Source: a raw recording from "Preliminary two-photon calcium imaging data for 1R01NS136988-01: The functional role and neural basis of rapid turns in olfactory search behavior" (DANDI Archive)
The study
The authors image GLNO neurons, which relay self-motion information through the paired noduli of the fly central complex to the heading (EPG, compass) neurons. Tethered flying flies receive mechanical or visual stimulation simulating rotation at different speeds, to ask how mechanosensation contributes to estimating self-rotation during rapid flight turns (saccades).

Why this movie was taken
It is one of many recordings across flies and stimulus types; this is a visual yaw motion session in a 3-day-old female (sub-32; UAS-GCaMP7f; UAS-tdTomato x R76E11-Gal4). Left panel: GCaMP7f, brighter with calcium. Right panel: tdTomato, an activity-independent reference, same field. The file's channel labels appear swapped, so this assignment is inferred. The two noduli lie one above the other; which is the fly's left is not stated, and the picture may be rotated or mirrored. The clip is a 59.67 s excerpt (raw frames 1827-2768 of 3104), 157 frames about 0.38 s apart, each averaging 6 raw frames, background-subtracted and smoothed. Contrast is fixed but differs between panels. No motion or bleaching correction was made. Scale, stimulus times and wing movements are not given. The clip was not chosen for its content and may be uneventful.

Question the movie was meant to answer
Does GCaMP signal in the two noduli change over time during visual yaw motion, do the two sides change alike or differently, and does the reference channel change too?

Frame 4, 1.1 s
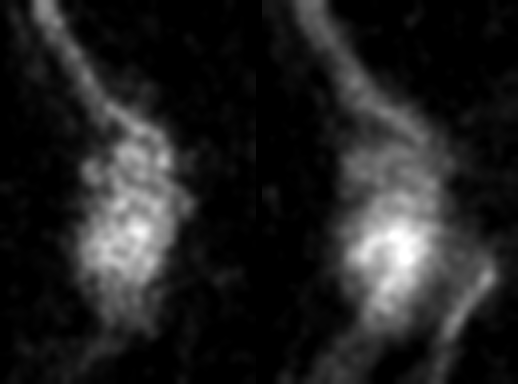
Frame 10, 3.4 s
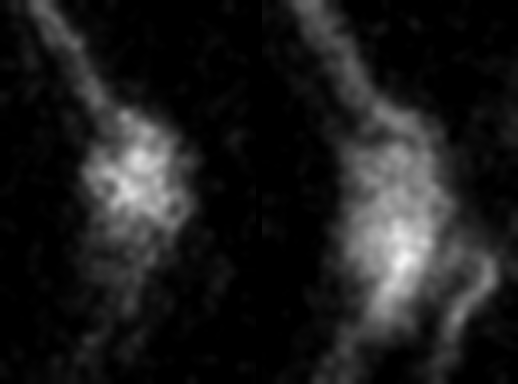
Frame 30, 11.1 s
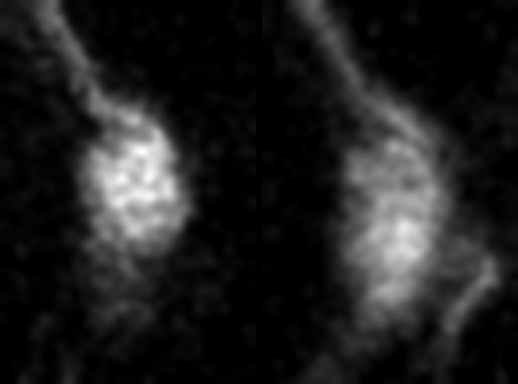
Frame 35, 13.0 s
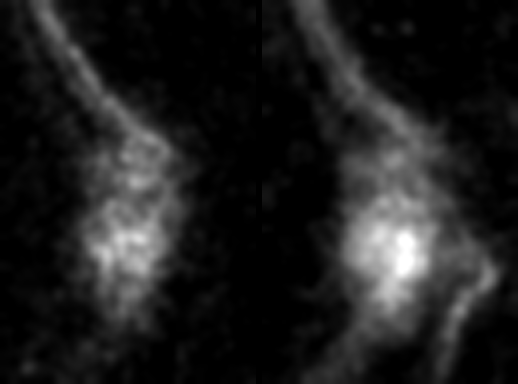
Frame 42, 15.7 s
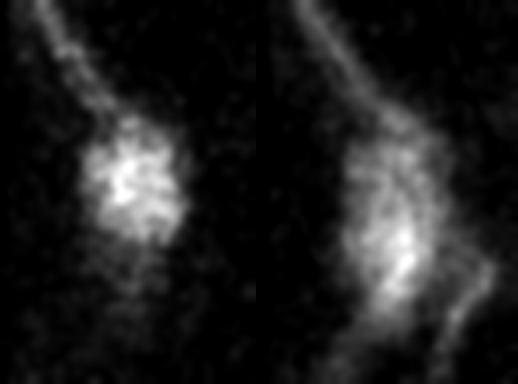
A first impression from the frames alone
The most pronounced lower-side leads recur roughly every 12 to 13 s. The notes call the alternation irregular and mention only a weak component near 12 s. The clearest or longest lower-side leads listed in the notes fall near 1.1-1.5, 13.0-14.9, 26.0, 39.0-40.2 and 51.3-52.4 s. Weaker lower-side gains near 7, 19.5, 32, 44.8 and 56-57 s fall roughly midway between them. This looks like a slow cycle buried under faster switching. GLNO neurons are thought to carry rotation signals, so a repeating visual yaw stimulus is the simplest guess, with the faster exchanges coming from the fly's own steering; slow internal or behavioural alternation is another. I picked the events after seeing them, troughs are common (about every 3 s), the 26.0 s lead lasted about one sample, and other lower leads (e.g. 49-50 s) do not fit.

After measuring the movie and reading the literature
Fly turn-relay neurons follow a hidden 12.5-second cycle
The see-saw of calcium between the two sides of a fly's turn-sensing relay repeats about every 12.5 seconds in four of five recordings made during visual rotation (one from each of four flies) and not in the single recording made during mechanical stimulation, so it probably follows the projected motion, although the stimulus times needed to prove that are missing.

The stimulus log, wingstroke traces and full recording are not available, so the cause of the rhythm described here is inferred.

GLNO neurons feed self-rotation information into the fly's compass through the paired noduli; the balance between upper and lower nodulus is therefore a natural turn signal. The first reader suspected that this fast see-saw hides a 12-13 s cycle, but picked the events by eye.

The cycle is real in this clip. The trace resembles itself 12.2 s later (0.47) and 25.2 s later (0.50), beyond two kinds of surrogate (p = 0.0003 each). One half predicts the other at r = 0.57. Simple unregistered regions give the same result, and separate pixel sets agree at 0.99. Tissue movement does not explain it. All five named strong leads are there, but only three stand out, and the 32 s lead is absent.

The period is significant in 4 of 5 visual-yaw movies, one from each of four flies. This fly's other session is the exception: marginal, with no cross-validated variance explained. The one mechanosensory movie, from another fly, lacks 12.5 s and repeats near 19 s. Placed on time since recording start, the visual cycles align more than random offsets do (p = 0.006-0.017); leaving out one movie at a time gives 0.008-0.052. Against this, rec_16171171 prefers 11.7 s, rec_16171169 fits this clip best with a 3 s shift, and moment-by-moment agreement between movies is weak. Taken together, a repeating visual protocol is likely, about 85%, but a different session-locked event or an internal rhythm is not excluded. Averaging and excerpting are unlikely to create it, though each clip holds only about five cycles.

The reader's division of labour needs correction. The strongest component is 4.2 s, the third harmonic of the cycle, so part of the fast exchange belongs to the repeating waveform. Even so, the average cycle predicts only 35% of the variance here. The rest is real signal, not photon noise; whether it is steering, changing gain or non-repeating stimulus is untested.

The record reports no result and no paper exists. The nearest work opened shows P-EN neurons signalling rotation in the noduli of walking flies (PMC5440168); locust nodulus neurons oppose left and right yaw (PMC10175609), and GLNO neurons feed P-ENs (PMC9477501). I found no published GLNO recording in flight, but what is recovered is probably mainly the experimenters' protocol: useful for aligning the data, modest as biology.

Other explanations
1. Internal or behavioural alternation near 12-13 s: about 0.07. Against: shared period in 4 flies and alignment to recording onset. For: cycle-to-cycle variability, weak second session of this fly, alignment only moderate. 
2. Another session-locked event such as an air puff or light change: about 0.05; not testable without the log. 
3. Motion, focus, scanner, averaging or excerpt artefact: about 0.02. Opposed sides, landmark controls, raw-ROI agreement and the mechanosensory movie at the same frame rate speak against it. Averaging six frames greatly attenuates activity near the 2.6 Hz output rate, so aliasing into a 12.5 s cycle is unlikely (inference); excerpting cannot create alignment across clips with different starts, but it limits each to about five cycles. 
4. Chance from selecting troughs: about 0.01. It applies to the reader's list, not to the unselected tests. 
Within the best explanation: optomotor steering locked to the stimulus, with GLNO following motor output or feedback and not vision directly, contributes with about 0.35 probability; not separable without wingstroke data.

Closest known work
Nearest: PMC5440168 (passages opened), Turner-Evans 2017: P-EN calcium in the paired noduli correlates with angular velocity, mirror-symmetrically. Same: opponent nodulus signals tied to rotation. Differs: P-EN not GLNO, walking in darkness, not visual yaw in flight. 
PMC10175609 (passages opened): a locust CL2 (P-EN-like) nodulus neuron raises firing for one simulated yaw direction and lowers it for the other. Differs: locust, electrophysiology, downstream columnar type. 
PMC9477501 (passages opened): connectome, GLNO provide input to PEN neurons. Differs: anatomy only. 
PMC10705278 (passages opened): LNOa nodulus inputs have single-peaked tuning to airflow direction. Differs: cell type and stimulus. 
Left as new: only that GLNO sides see-saw with a shared repeating cycle in visual-yaw sessions of 4 flies; none of the passages read shows GLNO activity in flight.

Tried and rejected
Frame-by-frame agreement between movies in absolute time: mostly weak (main with the same fly's second session r = 0.06; range -0.08 to 0.44). Folded waveforms agree better (main with second session 0.65, with rec_16171169 only 0.34; second session with the other three flies 0.01, 0.00, 0.11). First registration followed the signal (r = 0.73); landmarks did not, so that estimate was probably biased by red bleed-through. Clustering the deepest minima failed (R = 0.19). A single 12.5 s sinusoid describes the main clip poorly (13.5%). My earlier 46% and 70% 'unlocked' figures came from in-sample fits and are replaced by cross-validated ones. The mechanosensory movie has its own significant comb peak at 9.55 s (p = 0.005-0.008), so periodicity as such is not special to visual sessions; the 12.5 s value is.

